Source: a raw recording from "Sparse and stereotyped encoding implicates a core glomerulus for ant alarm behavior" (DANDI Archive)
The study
The authors image odour-evoked calcium signals in the antennal lobe, the brain's first smell centre, of living clonal raider ants (Ooceraea biroi), to ask how alarm pheromones are represented across glomeruli and how alike this is between individuals. Ants were given alarm pheromones, general odorants or paraffin oil (control).

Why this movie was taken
It is one recording of that collection, not chosen for what it shows and possibly uneventful. A worker aged 97-104 days, with GCaMP6s in olfactory sensory neurons (ObirOrco-QF2, 15xQUAS-GCaMP6s; also ie1-DsRed), received the alarm pheromone 4-methyl-3-hexanol (3%) from 2.3 to 7.3 s. Two-photon imaging of the right antennal lobe; up is lateral, right anterior, but the picture may be rotated or mirrored. Maximum projection of 8 planes, 15 µm apart, 35-140 µm deep, so depth is lost. Left: fluorescence, dim planes brightened, fixed contrast. Right: largest rise over the first two volumes, black 0% or less to white +150%; falls are hidden, and movement or depth drift can cause speckle, patches or bright edges. Sideways shifts were corrected plane by plane; bleaching was not. 40 frames, about 1.2 s apart, 0 to 47.18 s; 0.385 µm per pixel.

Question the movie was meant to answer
Does fluorescence in the antennal lobe change around the odour, where and when, and can any change be told from movement or drift?

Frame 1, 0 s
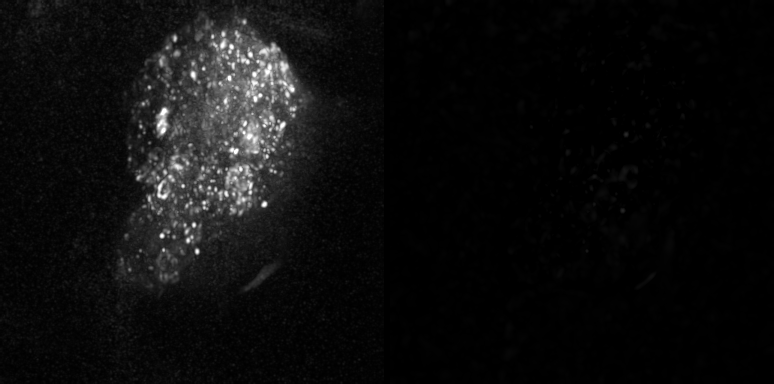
The antennal lobe is at rest, about two seconds before 4-methyl-3-hexanol arrives. GCaMP6s sits in the axon terminals of Orco-expressing olfactory sensory neurons, which leave the antenna and end in glomeruli, the knots of neuropil where they synapse onto projection neurons and local interneurons. Work in insects generally shows that neurons sharing a receptor tend to converge on one glomerulus, so an odour becomes a spatial pattern of activity; ants have several hundred glomeruli. When receptors bind odour, spikes invade the terminals, voltage-gated channels admit calcium, and GCaMP6s brightens. The experiment therefore reads sensory input, and asks which glomeruli carry this alarm signal.

The resting fluorescence outlines a large oval lobe with a dimmer, narrower extension at one end. Within it, the diffuse haze and a few rounded or ring-like patches are probably glomerular neuropil, with glomeruli from different depths overlapping. The many sharp bright dots are perhaps swollen axon segments or accumulated indicator, and brightness alone does not mean they are active. The change map is nearly empty, as it must be when this volume helps define its own baseline; its faint specks and small arc set the level of noise and slight motion against which a response must stand out.

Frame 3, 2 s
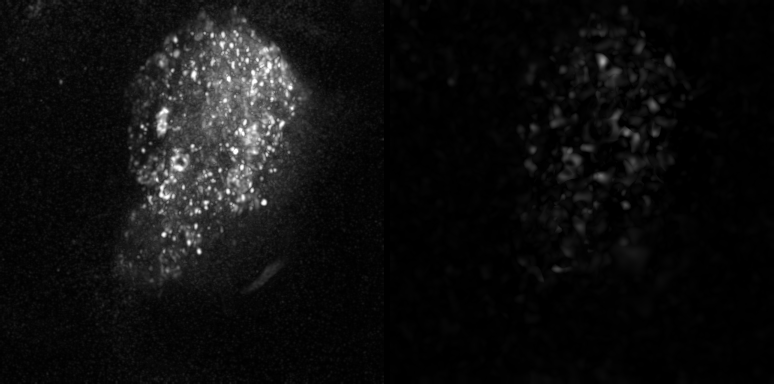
The lobe most probably shifts in depth as the odour period begins, so an olfactory response cannot yet be separated from movement. The volume a second earlier still matched baseline. In this one, which starts close to valve opening at 2.3 s, small rises appear across nearly the whole lobe at once, down into the narrow extension. Sensory input confined to certain glomeruli should fill compact, rounded territories. Here the rises are scattered fragments and crescents.

The resting anatomy changes too: a ring-like profile becomes distinct on one flank while a neighbouring ring and the patch near the lobe's lower edge lose definition. Terminals do not rearrange in a second, so tissue has probably moved through the imaging planes. A paraffin-oil trial in the same ant shows the same scattered rises in the same volume, so odour is not needed to produce them. The switch of airstream, muscle contraction or haemolymph pumping could each move the brain. Calcium entry in some terminals may be hidden within this speckle; a glomerulus-shaped rise that persists and then decays would be stronger evidence.

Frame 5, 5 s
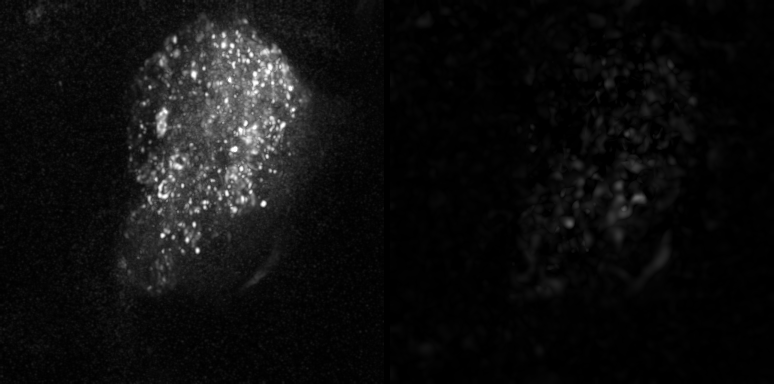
The lobe most likely moved further out of its resting depth and then largely returned, all while the 4-methyl-3-hexanol valve was open. About 1.3 s into the odour period, the flank ring showed its strongest rise, with patches across the mid-lobe and in the extension. By now the ring has almost gone and its neighbour and the patch near the lower edge are distinct again, much as at rest. A sliver of tissue outside the lobe faded and reappeared in step, which olfactory calcium would not explain but a shift in depth would.

Paraffin oil alone, in this ant and in another, gives a burst of rises in the same volumes, so the excursion is probably tied to the start of stimulation rather than to the odour. A brief, adapting sensory response is possible, but GCaMP6s decays slowly, and calcium would not swap one ring for another. What remains is a weak cluster of rises around and below the lower-edge patch. It could be calcium entering a few terminals, or leftover displacement, since the outside sliver also registers a rise. No clear glomerular response stands out yet.

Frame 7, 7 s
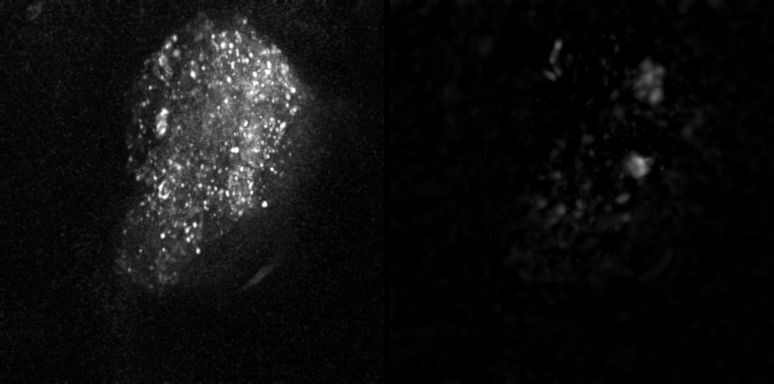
Two small groups of sensory terminals now probably take up calcium, the first sign of an olfactory response that looks glomerular. One compact, rounded territory in mid-lobe, barely hinted at 5 s, stands out by 6 s and is stronger at 7 s in the same place. A second, lobulated territory nearer the lateral end emerges within a single volume, while the resting anatomy barely changes from 6 to 7 s. Compact shape, and persistence in the first case, are what spikes invading converging axons would produce, while the widespread speckle has subsided.

They emerge late, about 4 to 5 s after valve opening. A repeat trial in this ant and trials in two other ants show a lateral territory rising steeply in this same volume, so odour is probably slow to reach or build up at the antenna. In a related study with this preparation, responses were typically not yet detected in the first five volumes (PMC11265976). Thin streaks also appear at the opposite lobe margin, where a ring has become more distinct. Displacement could contribute, but that margin also brightens in the repeat and hardly in paraffin oil, so weak sensory input there is at least as likely. The lower-edge cluster has largely faded as the outside sliver's rise weakened, which favours movement for that earlier signal.

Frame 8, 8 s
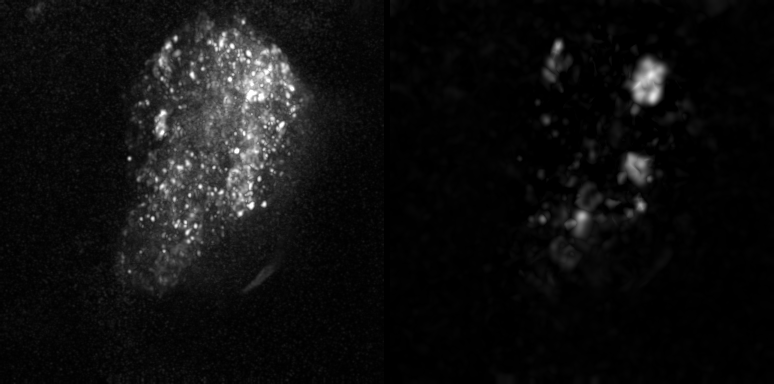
The sensory terminals in the more lateral territory now probably carry a clear calcium response, even though the valve has just closed. Its lobulated outline has held its place since 7 s while its core has gone from about 30% to nearly 90% above baseline, overtaking the mid-lobe territory, and it now shows in the fluorescence itself. Terminals filling one bounded area together fit sensory axons converging on a glomerulus. The continued rise could reflect odour lingering at the antenna, ongoing spiking, or slow GCaMP6s kinetics. The mid-lobe territory also strengthens, by about half, while its internal pattern changes, so the two differ in time course.

Near the narrow extension an elongated patch lights up within this one volume, with a faint ring touching it and a fainter oval further down. The streaks at the opposite margin thicken. The lobe has shifted in depth again: a ring on the flank has lost definition while the sliver outside the lobe has sharpened, so the scattered fragments here are ambiguous. Movement could also have altered the size of the lateral rise, but would not readily explain its compact, stationary growth.

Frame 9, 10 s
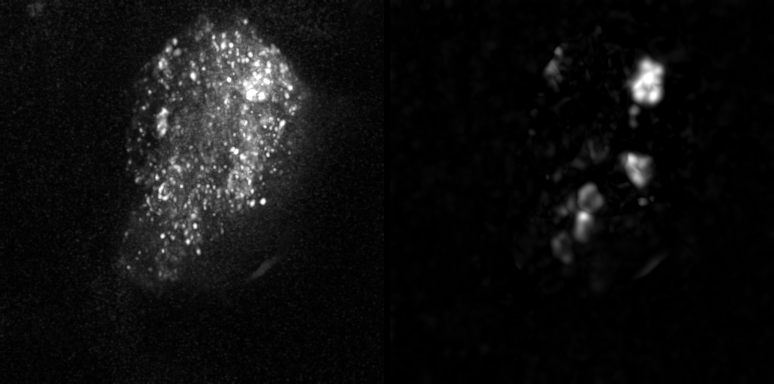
Terminals in four territories now carry more calcium, and two weaker ones probably do too, although the odour valve closed more than two seconds ago. The lateral territory keeps its lobulated outline and rises again, its core averaging about 110% above baseline, and the mid-lobe one becomes stronger and more even. Slow GCaMP6s decay can explain a signal that persists, but one still growing suggests continued calcium entry, probably from odour lingering at the antenna or prolonged receptor firing.

Near the narrow extension, the faint ring has become a filled, rounded body, and the elongated patch touching it has held its place. Their growth while the surrounding speckle fades favours sensory input to further glomeruli. A fainter rounded body further into the extension grows with them. The streaks at the opposite margin are fading, perhaps a briefer input. Depth shift has not gone: the sliver outside the lobe registers a faint rise, and a ring on the flank has become distinct. Paraffin oil in the same ant raised no such compact territory at this stage. In this species alarm pheromones are known to excite only a few of about 500 glomeruli (PMC11265976), which fits so sparse a pattern. None of the four main territories has yet begun to decay.

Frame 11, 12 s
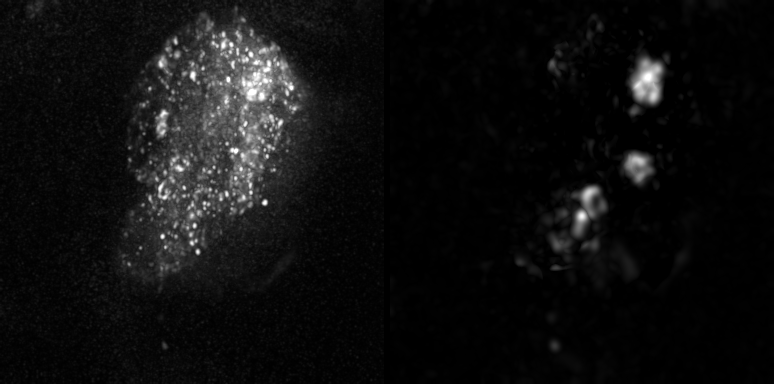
The responding sensory terminals have stopped gaining calcium overall and may be starting to recover, almost five seconds after the valve closed. The lateral territory is slightly weaker than at 10 s but keeps its lobulated outline, and the mid-lobe one has also lost some of its peak while becoming rounder. The ringed territory near the extension and the patch touching it are only now at their strongest, so glomeruli differ in timing. Less receptor firing, with slow GCaMP6s decay, could give this plateau.

The lobe is moving again, however, so the small drop is not secure. The patch near the lower edge has lost definition, the sliver outside has faded, and a spot well beyond the lobe now registers a rise that olfactory terminals would not explain. The four main territories survive this shift, which strengthens the case for calcium. The rounded one near the extension now has a clear rim and dim centre; in honeybees, sensory axons are mainly restricted to the outer region of glomeruli (PMC4148592), but a changed optical section could look similar. The weaker body further into the extension has broken into fragments, yet is still as bright as its neighbours' timing would predict, so it may be another responding glomerulus.

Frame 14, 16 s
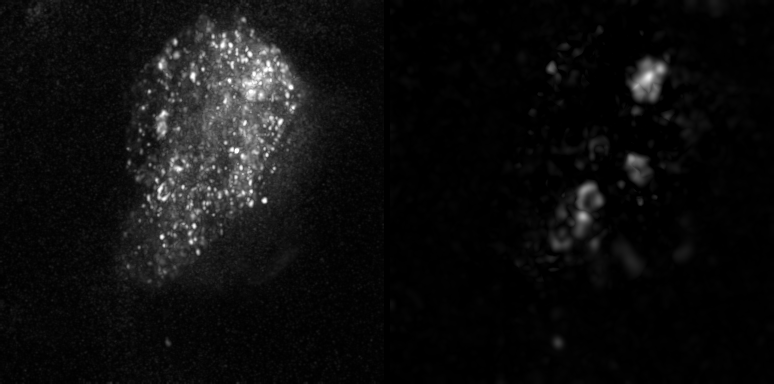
The responding terminals are probably clearing calcium, but slowly: more than eight seconds after valve closure, all four main territories remain raised. The lateral one keeps its lobulated outline while its core slips down gradually, from just under 100% above baseline at 12 s to about 65%, with no abrupt loss. That is longer than GCaMP6s decay after brief firing would usually explain, so odour lingering at the antenna or continued receptor firing probably sustains calcium entry. A repeat trial in this ant gives nearly the same lateral time course.

The mid-lobe territory does not fade smoothly. It goes from rounded to wedge-shaped, back to rounded, then to a weaker wedge, while the ringed territory dims, recovers and dims again. Such reversals fit the lobe moving back and forth in depth better than bursts of calcium, so neither gives a clean decay rate yet. The ring's dim centre survives these shifts, which favours a real difference between rim and core. The fragments beside it also persist with little loss, probably as a weaker fifth territory. A new, very faint mid-lobe ring remains ambiguous.

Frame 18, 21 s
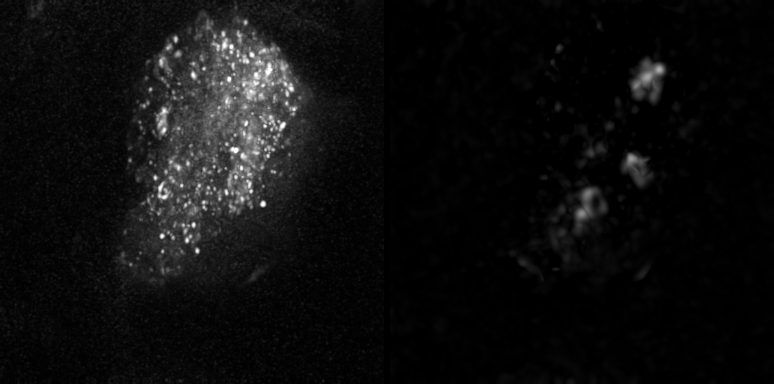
The main responding terminals are still clearing calcium slowly, more than 13 s after valve closure. The lateral territory gives the best evidence: its core falls below half of its peak at about 18 s while its lobulated outline stays put, and a small spot at one corner fades less than the rest, perhaps because a few axon branches or swellings clear calcium more slowly. The ringed territory and the patch touching it also dim, and the ring's dim centre remains. Lingering odour or continued receptor firing still seems the likeliest support for so long a signal.

The lobe keeps shifting in depth, most clearly by 21 s, when the sliver outside it becomes short and sharp and the spot beyond it disappears. The mid-lobe territory switches shape again, so its decay cannot be read. The faint mid-lobe ring was clearest at 17 s, then broke up; the same place also brightens around 17 s in a paraffin-oil trial, so it is more probably displacement. The fragments beside the ringed territory are patchy, but as a group they decline in step with the patch next to them, which keeps a weak fifth input plausible.

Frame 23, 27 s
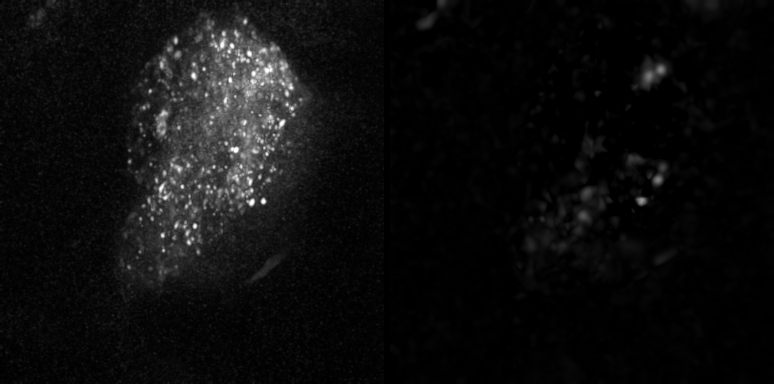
The responding terminals are now well into recovery, nearly 20 s after the valve closed. The lateral territory has lost most of its lobulated outline as its lower lobes sink towards baseline, leaving a short core and the corner spot. The spot again outlasts its surroundings, consistent with slower calcium clearance in a few swellings, although a small depth shift could also favour it. The ringed territory fades more gently until 25 s, and the patch touching it remains raised. Odour leaving the antenna and falling receptor firing would explain this decline.

Movement still distorts it. The mid-lobe territory broadens at 22 s, weakens at 24 s, partly returns at 25 s and breaks up by 27 s, so its final loss is not pure decay. At 24 and 27 s, tissue outside the lobe registers a rise just as sharp spots appear near the lower edge, matching bright dots in the fluorescence. These spots are more probably displaced structures than newly recruited terminals.

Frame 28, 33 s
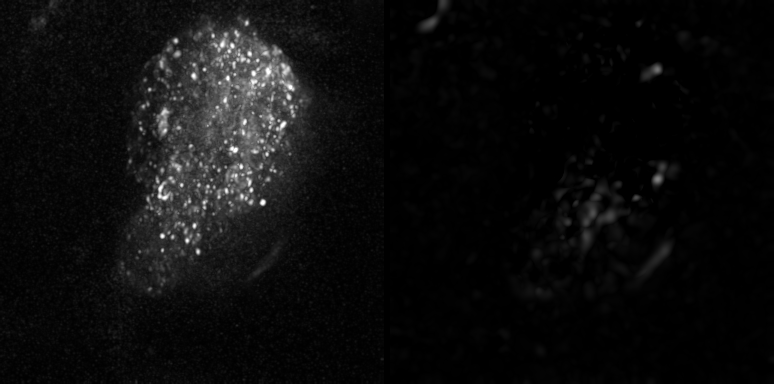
The responding terminals are close to baseline, about 25 s after the valve closed, and movement now produces more apparent change than olfactory calcium does. The lateral territory is the only one still readable throughout: its core shrinks and dims slowly while the corner spot, after losing brightness by 28 s, stays in place through every shift. Residual calcium in a few swellings could explain this, but so could a small lasting depth offset, so the spot alone no longer shows continuing odour input.

The ringed territory and its neighbouring patch are lost among spots at 28 s, faintly recognisable again at 30 s, and then disappear into other structure. Spots scatter along the lobe's flank and lower half at 28 s and largely subside by 31 s, then an irregular mesh appears near the extension at 33 s. The sliver outside the lobe brightens with that mesh, and a separate piece of tissue beyond the lobe's lateral end, already raised at 31 s, stays bright, while a flank ring has become distinct. This points to displaced tissue rather than a second wave of sensory firing.

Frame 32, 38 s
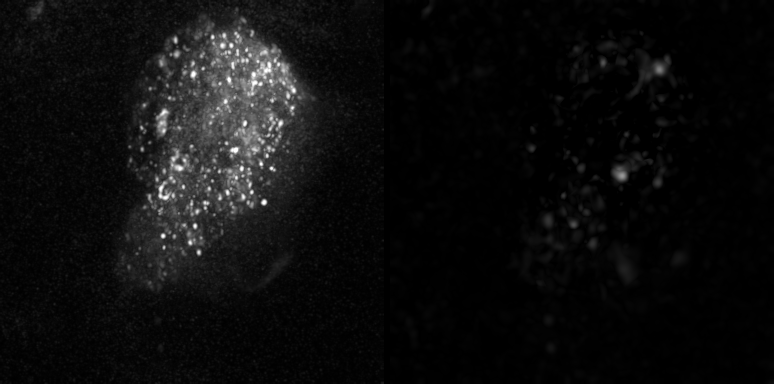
The sensory terminals show no convincing new odour response 30 s after the valve closed, and the lobe is still shifting in depth. The mesh near the extension breaks up within one volume as the rises in the sliver outside and in the tissue beyond the lobe's lateral end collapse with it, which supports displacement over a second wave of firing.

At 38 s a compact spot lights up in mid-lobe, with little at that exact place a volume earlier. Spontaneous or late firing in a few axons could do this, but fragments spread over the lateral end in the same volume and a flank ring becomes distinct again, and the anatomy now resembles that of the early shift at 4 s, so a swelling carried into the imaging plane is likelier.

The lateral territory's core shrinks to a stub by 36 s, then a curved streak like one seen at 4 s replaces it. Its corner spot brightens again by about half over this interval while the core goes. Slowly clearing calcium would only fall, so a lasting depth offset is the better explanation, although a small late calcium rise in one swelling cannot be excluded.

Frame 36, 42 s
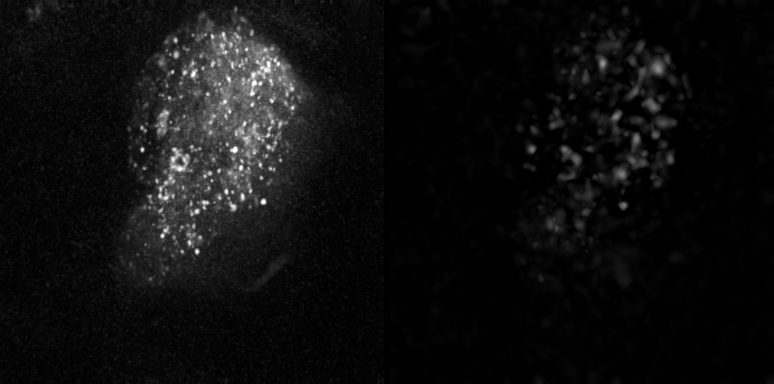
The lobe makes another abrupt depth shift by 42 s, and the sensory terminals give no convincing sign of a second odour response. Rises break out across most of the lobe within one volume, as fragments and an arc rather than filled glomerular territories. The flank ring sharpens as its neighbour and the patch near the lower edge lose definition, and the sliver outside changes shape. That repeats the anatomical swap seen around 2 to 4 s, now 35 s after valve closure, so it strengthens the case that the early speckle was movement and shows that such movement does not require odour.

The curved streak beside the corner spot disappears from 39 to 41 s and returns at 42 s, probably because the lobe revisits a similar depth. The mid-lobe spot, however, fades only slightly through 41 s and is still there after the shift at 42 s, now among many other fragments. That makes a brief displacement at 38 s less sufficient: a lasting offset or local calcium in a few axons both remain possible.

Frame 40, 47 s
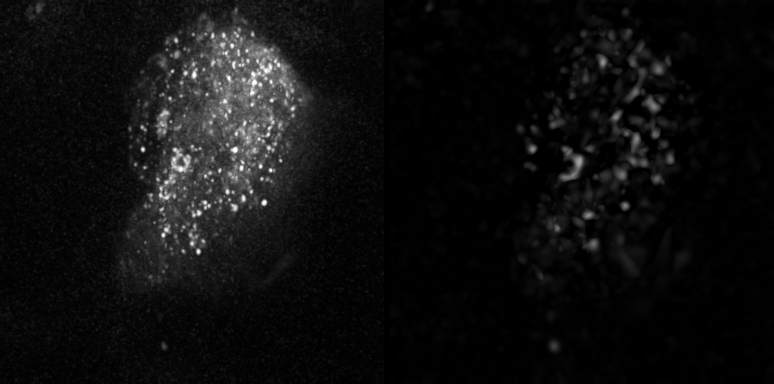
The sensory terminals show no new glomerular response as the recording ends 40 s after valve closure; the lobe instead stays near the displaced depth it reached at 42 s, with smaller swings around it. Most fragments hold their places from 42 to 47 s. On top of that, the arc on the flank ring is stronger at 42, 45 and 47 s and weaker at 44 and 46 s, while a small spot at the lower edge does the reverse. Calcium clears too slowly from GCaMP6s to explain such opposed swings, but structures entering and leaving the planes would. At 47 s the lobe goes further: the arc peaks, the sliver outside fades and the spot beyond the lobe reappears. The corner spot dims in that same step, which favours a depth offset over trapped calcium.

The lateral territory, with its delayed, stationary rise and slow decay, remains the best evidence for odour-driven input. A second 4-methyl-3-hexanol trial in this ant reproduces it and the territories in mid-lobe and near the extension, and two other ants show a similar lateral one, while paraffin oil gives only scattered fragments. That links them to the odour, though not specifically to alarm, which would need other odorants.

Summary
In the ant antennal lobe, Orco-expressing sensory axons end in glomeruli. When odour makes them fire, calcium enters their terminals and GCaMP6s brightens. The lobe was quiet at 0 s. At 2-4 s, as the 4-methyl-3-hexanol valve opened, scattered rises and swapped ring profiles showed mainly a depth shift, which paraffin oil alone also produced. By 6-7 s, terminals in a compact mid-lobe territory and a lobulated lateral one took up calcium. The lateral signal kept growing after the valve closed at 7.3 s and peaked near 10 s, its core about 110% above baseline. A rounded territory and an adjoining patch near the narrow extension rose from 8 s and peaked near 12 s; a weaker body beside them and a strip at the lobe margin probably responded too. The lateral territory recovered slowly: it fell below half its peak at about 18 s, had lost most of its outline by 27 s and was a small core at 33 s. The lobe moved throughout, and from 28 s displacement dominated. At 42 s it shifted to a depth resembling that at 2-4 s and stayed near it, with no convincing second response.

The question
Yes, for the main changes. Four compact territories brighten after the odour period begins and can be told from movement. The lateral one is the best case: it emerges at 7 s, when the anatomy barely moves, keeps its place and outline through several depth shifts, and declines gradually. The mid-lobe territory and the two near the extension change shape with movement, but when the lobe later returns to a similar depth (36 s compared with 12 s) all four are close to baseline, so depth alone cannot explain them. The scattered rises at 2-4 s and 42-47 s are mostly displacement, since rings swap and tissue outside the lobe changes with them. A second trial with the same odour in this ant repeats the four territories, and two other ants show a similar lateral one. Paraffin oil in this ant and in another gives scattered fragments but no such territory. The response therefore follows the odour. Whether it is specific to alarm signals cannot be told here, and falls are hidden.

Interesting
1. The lateral response starts about 5 s after valve opening and outlasts its closure by about 20 s. The delay recurs in a repeat trial and in two other ants, so slow delivery of odour is its likeliest cause. The slow recovery could come from odour lingering at the antenna or from receptor neurons that keep firing, which might prolong an alarm state. I am sure of the time course, but not of the cause of the slow recovery. Measuring odour delivery with a photoionisation detector while recording from antennal sensilla would separate these.

2. The rounded territory near the extension has a bright rim and dim centre from 12 s to at least 21 s. Sensory terminals may occupy mainly the glomerular rim, as in honeybees (PMC4148592). I am moderately unsure, because optical sectioning could mimic this. Finely spaced stacks with a synaptic counterstain would test it.

3. The lobe shifts abruptly and seems to revisit similar depths, both as the valve opens and long afterwards. Because paraffin oil gives the early shift too, the switched airstream or the ant's reaction to it is a more likely trigger than odour; muscle contraction or haemolymph pumping could drive the later ones. I am confident of the movement, not its source. Faster imaging with simultaneous video of the ant, with and without valve switching, would help.

